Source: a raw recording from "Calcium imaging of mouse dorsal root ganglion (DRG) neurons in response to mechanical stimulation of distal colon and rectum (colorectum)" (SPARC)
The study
The authors record from whole DRGs ex vivo, still connected to the colorectum, to characterise how colorectal afferents respond to mechanical and chemical stimuli and where their cell bodies lie in thoracolumbar and lumbosacral ganglia.

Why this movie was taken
It is one of many recordings across mice, ganglia and stimuli, not chosen for what it shows. It films the L2 DRG of a female mouse (19.5 weeks, zymosan group; the record does not explain the group). The stimulus, read from the file name, is mucosal shear (fluid flow along the colorectal lining); onset times are not recorded. VGLUT2 sensory neurons express GCaMP6f (brighter when calcium rises); only a small share of a ganglion's neurons serve the colon. Widefield. Top: fluorescence as deposited, reduced in size. Bottom: same field, aligned, showing each spot's rise over baseline relative to its surroundings (black none, white 4%), lightly smoothed; it hides field-wide changes, and movement, focus shifts or debris can light it up. 175 frames, 0 to 34.8 s, one in 12 kept, so brief events can be missed. Scale not recorded; the record's frame rate does not fit this file.

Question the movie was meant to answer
Do any neurons in this ganglion change fluorescence during the recording, and if so which, when and for how long?

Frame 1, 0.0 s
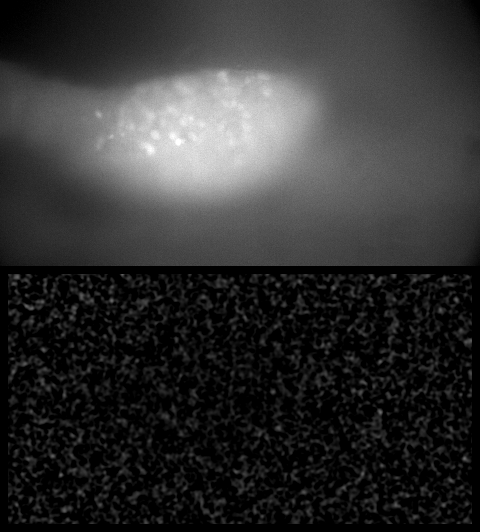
The L2 ganglion is a swelling packed with sensory cell bodies, and a paler strand continuing from its tapered end is probably root or spinal nerve. Each neuron is pseudounipolar: one axon splits, with one branch running to peripheral tissue and the other toward the spinal cord. L2 afferents reaching the colorectum generally travel in the lumbar splanchnic nerves, and most L2 neurons serve skin, muscle or other targets instead.

Flow across the mucosa may deform endings in or near the lining and open mechanically gated channels; epithelial cells could also relay the stimulus chemically. If spikes result and invade the soma, voltage-gated calcium channels open, calcium enters and GCaMP6f brightens. The soma thus reports, slowly and indirectly, what happened at a distant ending, and the experiment asks which somata do so.

At this moment no neuron stands out as active. Dozens of somata are visible by their GCaMP6f fluorescence, some much brighter than others, but this could reflect expression level, depth or resting calcium rather than firing. Out-of-focus light from deeper tissue fills much of the ganglion and would dilute small responses. The change map holds only fine noise, somewhat weaker over the bright ganglion than outside it, as photon noise would be, giving a quiet starting point for comparison.

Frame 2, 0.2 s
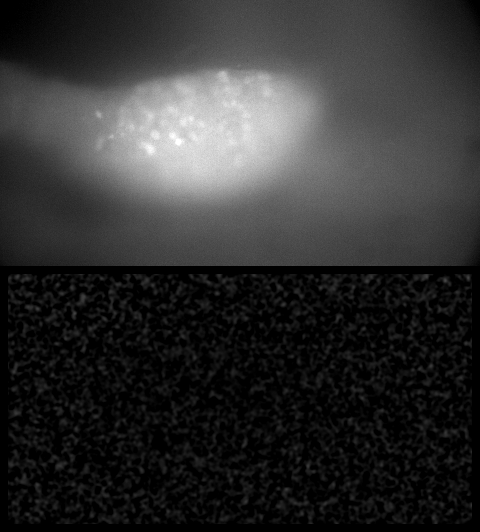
The L2 neurons stay quiet over this fifth of a second: the same somata remain visible, and none brightens in a soma-sized patch on the change map. GCaMP6f in other neurons begins to brighten within tens of milliseconds of spiking, so a strong burst should already have begun to show. The quiet therefore argues against a large calcium rise in the neurons in view, though a few spikes, or a response in a deep, blurred cell, could be lost. With no recorded onset, flow may not have started, or these cells may simply not supply the stimulated mucosa.

The map's speckle is fainter than before and has no cell-like pattern, so its fall is not neurons calming down. Because it remains weakest over the bright ganglion, small rises may be easier to detect there.

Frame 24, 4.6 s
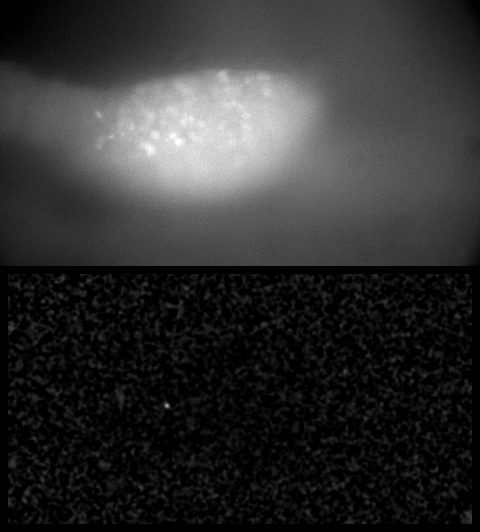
The first candidate for activity in this ganglion has appeared: one small spot, beside the brightest pair of somata, starts to brighten after more than three seconds of quiet. It first rises out of the noise at about 3.4 s and grows in the same place to roughly 60% of the 4% scale by 4.6 s. If this is GCaMP6f in a neuron, calcium is still accumulating, probably from repeated spikes arriving faster than the cell can clear it.

The spot is less than half as wide as most neighbouring somata, so it could be a small neuron, part of a larger one or an axon segment, but also settled debris. Tissue movement is less likely, because the edges of the other bright somata do not light up and the ganglion stays in register. Without an onset time, shear cannot be separated from spontaneous firing.

Toward the tapered end, a faint patch barely exceeds the noise and is not yet an event. The other visible neurons remain quiet.

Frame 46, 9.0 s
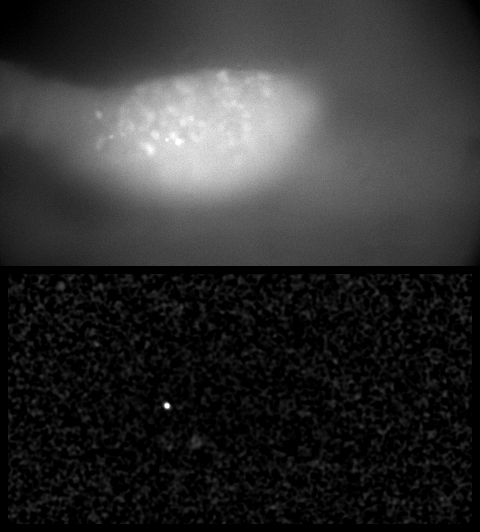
The candidate cell now behaves more like a firing neuron: its GCaMP6f signal keeps climbing to 5.4 s, loses about half its height by 6.0 s, holds at that intermediate level to 7.4 s, then rises steeply and passes the top of the 4% scale by 8.0 s. Calcium never returned to rest in between. The likely sequence is a first burst, slower firing that held calcium partly raised, then a stronger or longer burst. Falling and recovering in one place makes settled debris less likely, though a tiny bright object drifting through focus could still flicker this way. Whether the second rise marks shear or spontaneous bursting cannot be told.

A second responder joins at about 6.4 s in the deeper-looking, blurred part of the ganglion. It rises within about a second to a steady level well below 1%, keeps a round, soma-like outline somewhat wider than the sharp somata, and stays in place. This fits an out-of-focus neuron whose response is diluted by scattered light. It starts while the first candidate is in its dip, so it is not that cell's light spilling over. From about 8 s a third, still weaker patch may be appearing beside it.

The faint patch toward the tapered end is gone by about 6 s; a brief, weak response there is possible but unconfirmed. Sharply focused somata stay quiet.

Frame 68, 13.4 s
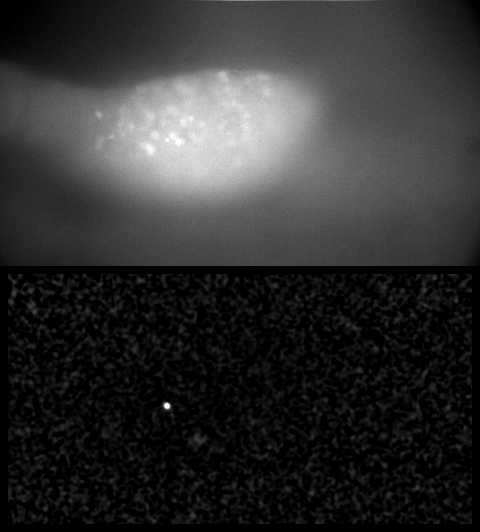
The first candidate neuron is now in a sustained high-calcium state: its GCaMP6f signal stays at the top of the 4% scale in every frame from 9.0 to 13.4 s, already much longer than its first peak. The raw fluorescence shows a flat plateau near its maximum, more than twice the map's ceiling, rather than a slow decay from a higher peak. The earlier signal lost half its height within about 0.6 s, so this cell can apparently clear some calcium quickly, and the plateau probably needs continued calcium entry from ongoing spikes. Separate bursts closer together than the indicator can resolve would look the same. Tonic firing would suit a slowly adapting ending under steady flow, but spontaneous discharge fits too. A steady signal also fits a particle settled in focus, so the earlier fall and recovery remain the better evidence for a neuron.

The second responder holds a steady, weak elevation in one place, as expected of an active neuron below the focal plane. The third patch beside it is present to about 12 s, then sinks into the noise, so it is still doubtful. No sharply focused soma joins in, so the detectable response remains sparse.

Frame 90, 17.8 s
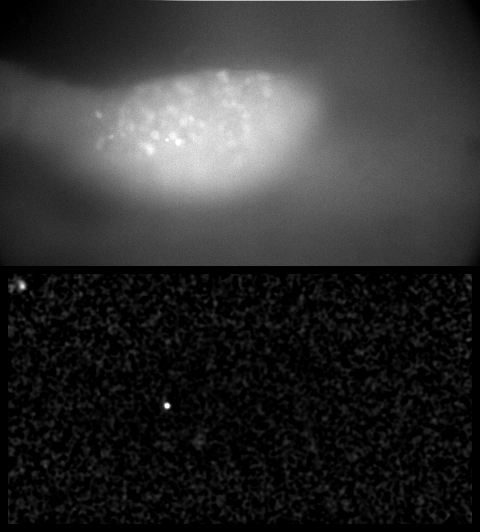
The first candidate neuron is still in its high-calcium state: its GCaMP6f signal stays at the top of the 4% scale in every frame to 17.8 s, almost ten seconds in all, although the raw fluorescence slips by about a tenth after roughly 16 s. Ongoing spikes are a likely cause, but not the only one. In other work on sensory neurons, mitochondria that take up calcium during larger loads produce a shoulder or plateau as the signal declines (PMC3481352), which could outlast the firing. The faster partial fall earlier could then simply have followed a smaller calcium load. A particle settled in focus would also look this steady.

The second responder keeps its weak elevation and eases by 17.0–17.8 s. The third patch returns from about 15 s, in the same place as before. Two blurred, soma-sized spots that brighten where they were and do not drift are best read as deeper neurons, the third with less confidence.

A new bright patch enters at about 17.5 s, well outside the ganglion in dark background beyond the strand where no somata are visible, so it is probably drifting debris. No sharply focused soma is recruited.

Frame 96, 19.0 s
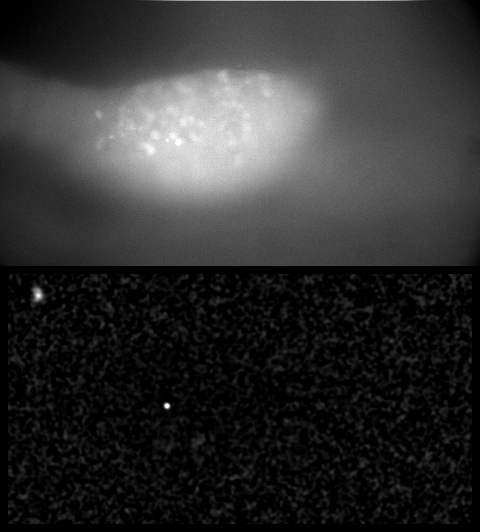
The first candidate neuron remains in its high-calcium state, now about eleven seconds long, with its GCaMP6f signal at the top of the 4% scale in every frame to 19.0 s. Beneath that ceiling calcium is already easing: the raw fluorescence has slipped to about three-quarters of its plateau, so clearance is probably starting to outpace entry while the saturated map hides it.

The patch outside the ganglion is now better supported as debris: it changes shape, barely moves until 18.6 s, then shifts toward the ganglion by 18.8 s. No fixed soma would do this, so it says nothing about neural activity. The first candidate keeps exactly its place meanwhile, as expected of a cell embedded in the ganglion, although a stuck particle would also stay put.

The second responder is weaker than before but still above the noise on average, flickering near the limit of detection from frame to frame, and the third patch is now about as strong. No sharply focused soma is recruited.

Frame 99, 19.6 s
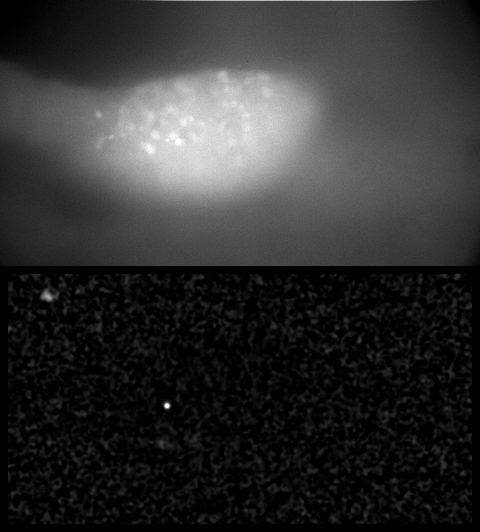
The first candidate neuron is still at the top of the 4% scale in every frame to 19.6 s, about 11.6 s in all, but its raw fluorescence stays below the plateau, at roughly three-quarters or less. The slow easing is therefore probably continuing out of the map's sight. Firing that is slowing down, with residual entry or mitochondrial release holding the signal up, could produce this gentle decline, and a stuck particle is still not excluded.

The two dim, soma-sized patches now lie side by side in the blurred part of the ganglion with similar strength, the second responder a little weaker than at its best and its neighbour a little stronger. Frame-to-frame changes in which looks brighter are no larger than the noise. Two weakly active deep neurons remain the better reading, because both sites are fixed and have stayed raised for seconds.

The object outside the ganglion keeps drifting toward it and fades for now, as debris turning or leaving focus would. No sharply focused soma is recruited.

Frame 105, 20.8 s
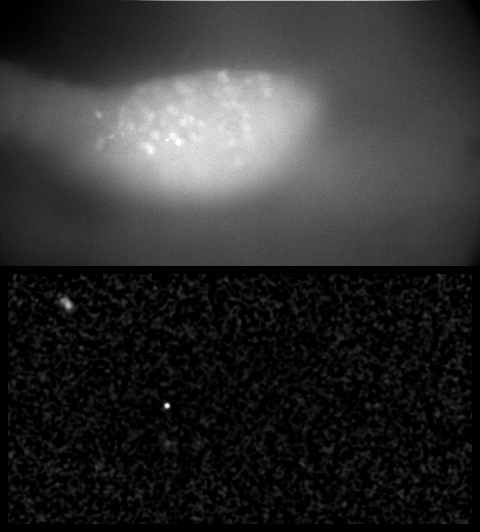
The first candidate neuron remains above the top of the 4% scale to 20.8 s, almost thirteen seconds after it first passed it, yet its raw fluorescence has sunk to little over half of the plateau. Calcium removal is slowly winning. Its activity stays local: the bright soma pair directly beside it does not light up. In other work, injury or inflammation enhances gap-junction interactions between neighbouring DRG neurons that involve satellite glia (PMC9916822). No such spread is detectable here, although weak coupling could be missed, and a stuck particle would also leave its neighbours dark.

The second responder weakens while the third patch reaches its greatest strength, at about 20.4 s. This slow exchange, on top of frame-to-frame noise, suggests two deep cells following separate time courses rather than one patch of scattered light, but both signals are small.

The debris outside the ganglion brightens again by 20.0 s, changes shape and drifts closer, probably tumbling in the bath. No sharply focused soma is recruited.

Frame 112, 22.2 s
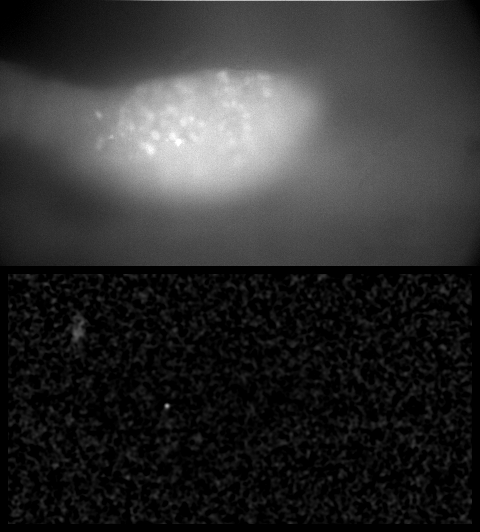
The first candidate neuron now comes visibly out of its high-calcium state: its GCaMP6f signal is still at the top of the 4% scale at 21.2 s, then falls step by step to about 60% of the scale by 22.2 s. The raw fluorescence was already easing, so this is the faster part of a decline under way for several seconds. Calcium removal exceeds entry, probably because firing has slowed or stopped while membrane pumps and the endoplasmic reticulum clear the load. The signal spent about thirteen seconds above the ceiling. Whether the fall marks the end of flow, adaptation of the ending or the end of a spontaneous burst is unknown.

The spot stays compact and in place as it fades, whereas the drifting debris broadens as it dims; this modestly favours a cell over a particle leaving focus. The second responder and the third patch are also weaker than at their best, but still above the noise on average. No sharply focused soma is recruited.

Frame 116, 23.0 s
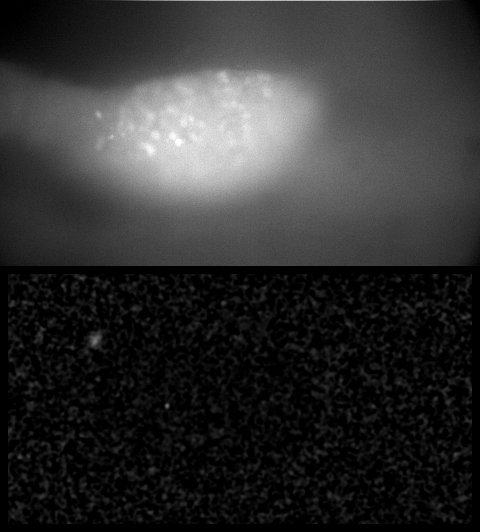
The first candidate neuron keeps clearing calcium: its GCaMP6f signal falls smoothly from 22.2 s to roughly 40% of the 4% scale by 23.0 s, without a rebound that would suggest a fresh burst. Below the map's ceiling this fall is slower than the earlier one: the first peak lost about half its height in 0.6 s and then held, whereas this one needs about 1.2 s to halve and continues downward. In DRG somata GCaMP6f signals usually return to baseline within 1–2 s of spiking (PMC6513768), so the indicator could account for part of this tail but not for the whole decline that began seconds earlier. A larger load released slowly from mitochondria, or residual spikes, could draw out the recovery.

The debris, still changing shape, drifts closer to the ganglion's edge; once over the somata it could disturb the readings there. The second responder and third patch are faint. No sharply focused soma is recruited.

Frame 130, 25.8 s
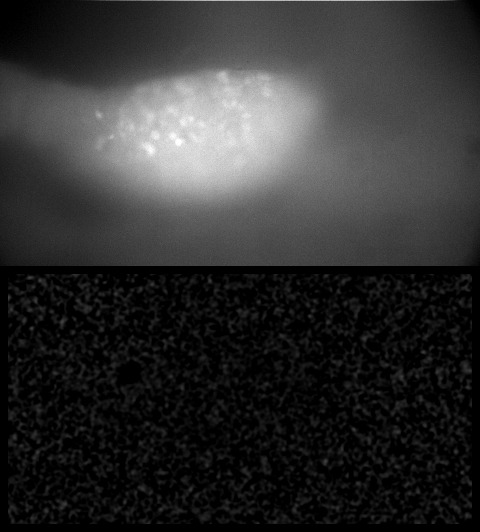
The first candidate neuron has finished clearing its detectable calcium load: its GCaMP6f signal is faint by 23.4 s, lost in the noise by about 24.6 s and has not returned by 25.8 s. The whole elevation, including the partial dip, therefore lasted about 21 s, with a tail of about three seconds below the map's ceiling. A gradual return to rest without new bursts fits firing that has largely stopped and pumps catching up with residual calcium release, though a particle leaving focus is not fully excluded.

The two deep responders fade with it: both patches weaken after about 24 s and are near the noise by the end of this interval. Three fixed sites that rose seconds apart and return to rest within a second or two of one another could share a drive that has ended, such as flow, but a coincidence of spontaneous discharges cannot be excluded.

The debris fades as it reaches the ganglion's edge, and a cell-free-looking dark patch then appears just inside, along its path, at 25.4–25.8 s. It probably scatters light, looking bright against dark background but shading bright tissue, so this is not neurons lowering their calcium. Over somata it would more likely hide a response than mimic one. No new soma is recruited.

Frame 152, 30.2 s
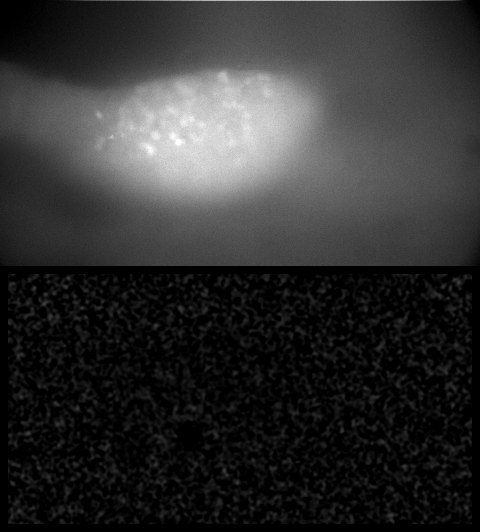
The L2 neurons stay at rest through 30.2 s: the first candidate shows no new GCaMP6f rise and no other visible soma is recruited. For about six seconds since its signal was lost, this neuron has probably fired little or not at all, with no detectable rebound burst, although a few spikes could pass unseen.

The only clear change is the dark patch, which slides from near the tapered end past the brightest soma pair at about 28 s and into the blurred part of the ganglion. Neurons falling quiet in sequence could in principle mimic this, but a continuous path that ignores soma positions fits drifting debris. Because it passed close to the first candidate, silence at about 27–29 s is weaker evidence of rest than silence before or after.

This passage also strengthens the case for a neuron: similar debris over the ganglion darkens the map, whereas the candidate brightened in place. A fluorescent particle remains possible.

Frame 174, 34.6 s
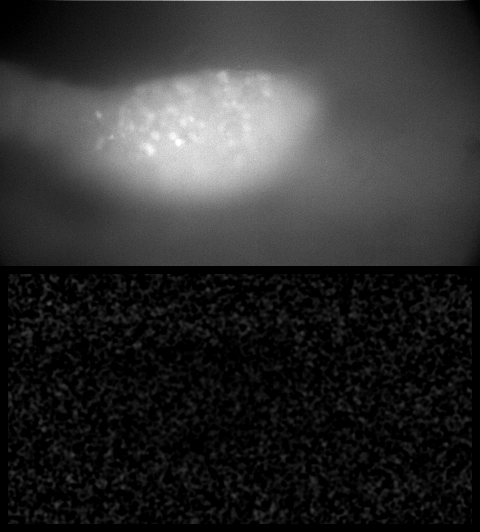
The L2 neurons remain at rest to 34.6 s: the first candidate has shown no detectable GCaMP6f rise for about ten seconds, and neither deep responder returns. Calcium entry in these cells has probably stayed low since their long elevations, without a detectable afterdischarge.

The debris reading is now stronger. The dark patch slides to the ganglion's far edge by 31.6 s, a faint bright streak appears just beyond it at 31.8 s, moves farther out by 33.2 s and is lost by 33.8 s. A particle that scatters light would switch this way on leaving bright tissue; neurons fixed in place would not.

Over the recording, then, one small probable neuron was active from about 3.4 to 24.5 s, with a partial dip at 6.0–7.4 s. A deep, blurred probable neuron was raised from about 6.4 to 25 s, and a third, weaker one from about 8 to 25 s with a gap near 13–15 s. Sparse activity is plausible because few L2 neurons serve the colon, but without an onset time or repeated stimulus in this recording, a shear response cannot be told from spontaneous firing.

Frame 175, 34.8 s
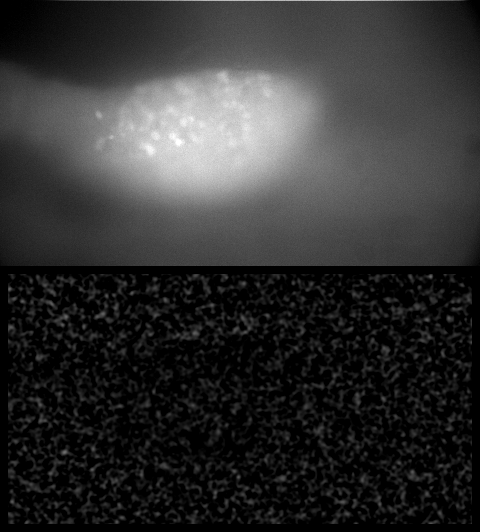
The L2 neurons end the recording at rest: the first candidate shows no GCaMP6f rise at 34.8 s, and no other visible soma brightens. Nothing here suggests renewed calcium entry, though 0.2 s adds little to the ten quiet seconds before it.

The map's speckle strengthens across the field, inside and outside the ganglion, with no soma-shaped pattern, so it is not a burst of activity. A similar strengthening marked the very first frame, probably because smoothing has fewer neighbouring frames to average at either end of the recording. Slightly brighter flecks along the ganglion's margin are close to this noise and lie at an edge where a tiny shift would show, so they are not counted as neurons.

The answer therefore stands at one small probable neuron with a long, two-stage calcium rise and two dimmer, deeper responders that overlapped with it, the last of them least certain. Their return to rest shows that the rises were reversible, but not that shear caused them.

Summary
Each L2 sensory neuron joins a distant ending to the spinal cord through one split axon. If shear excites an ending and the spikes invade the soma, calcium enters through voltage-gated channels and GCaMP6f brightens; pumps and internal stores then restore rest. The ganglion was quiet until about 3.4 s, when one small spot beside the brightest soma pair, probably a neuron, began to brighten. Its signal peaked at 5.4 s, lost about half its height by 6.0 s, held there to 7.4 s, and passed the map's ceiling by 8.0 s. It then held a plateau, probably through repeated spiking, eased from about 16 s, fell below the ceiling after 21.2 s and was lost by about 24.6 s. Two dimmer, blurred, soma-sized sites in the deeper part of the ganglion rose as well: one from about 6.4 s, the other, weaker and less steady, from about 8 s. Both faded at about 25 s. No sharply focused soma clearly joined in. A patch outside the ganglion from about 17.5 s, and a dark patch crossing it from 25.4 to about 31.6 s, behaved like drifting debris.

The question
The movie answers partly. One small probable neuron is raised from about 3.4 to 24.5 s, with a partial dip but no return to rest. A deep, out-of-focus probable neuron is raised from about 6.4 to 25 s, and a third, least certain, from about 8 to 25 s with a gap near 13–15 s. All three stay in place and recover while the resting somata around them do not change, which argues against movement or a focus shift. A fluorescent particle is not excluded for the first, which is less than half as wide as most somata. Weak, brief or other deep responses could be missed, and durations depend on an uncertain frame rate. Without stimulus onset, shear cannot be separated from spontaneous firing. In another shear recording of this ganglion the first candidate's position stays dark, so a repeatable shear response is not shown.

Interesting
1. The first candidate's calcium halved in about 0.6 s after its short peak but took about 1.2 s to halve below the ceiling after its long plateau, following a slow easing of several seconds. Larger stores of calcium in mitochondria, or continued spikes, could explain this. I am moderately sure of the difference, unsure of the cause, because the first fall was only partial. Electrical recording with calcium imaging, with and without block of mitochondrial uptake, would separate them.

2. The first candidate is small and nearly invisible at rest, while the brightest somata never responded. It may be a small-diameter neuron with low resting calcium or little indicator, so choosing cells by resting brightness could miss responders. Confidence is low to moderate, because only part of a cell may be visible. Colonic retrograde tracing, a structural marker and a depolarising stimulus would test this.

3. The three sites rose seconds apart, yet returned to rest within a second or two of one another, while the soma pair beside the first stayed dark. A shared drive that ended, such as flow, with different thresholds or conduction in each afferent could do this without coupling between neighbours. Confidence is low: the deep signals are under 1% and there is no stimulus clock. Repeated flow steps with recorded onsets, refocused on the deep sites, would test it.

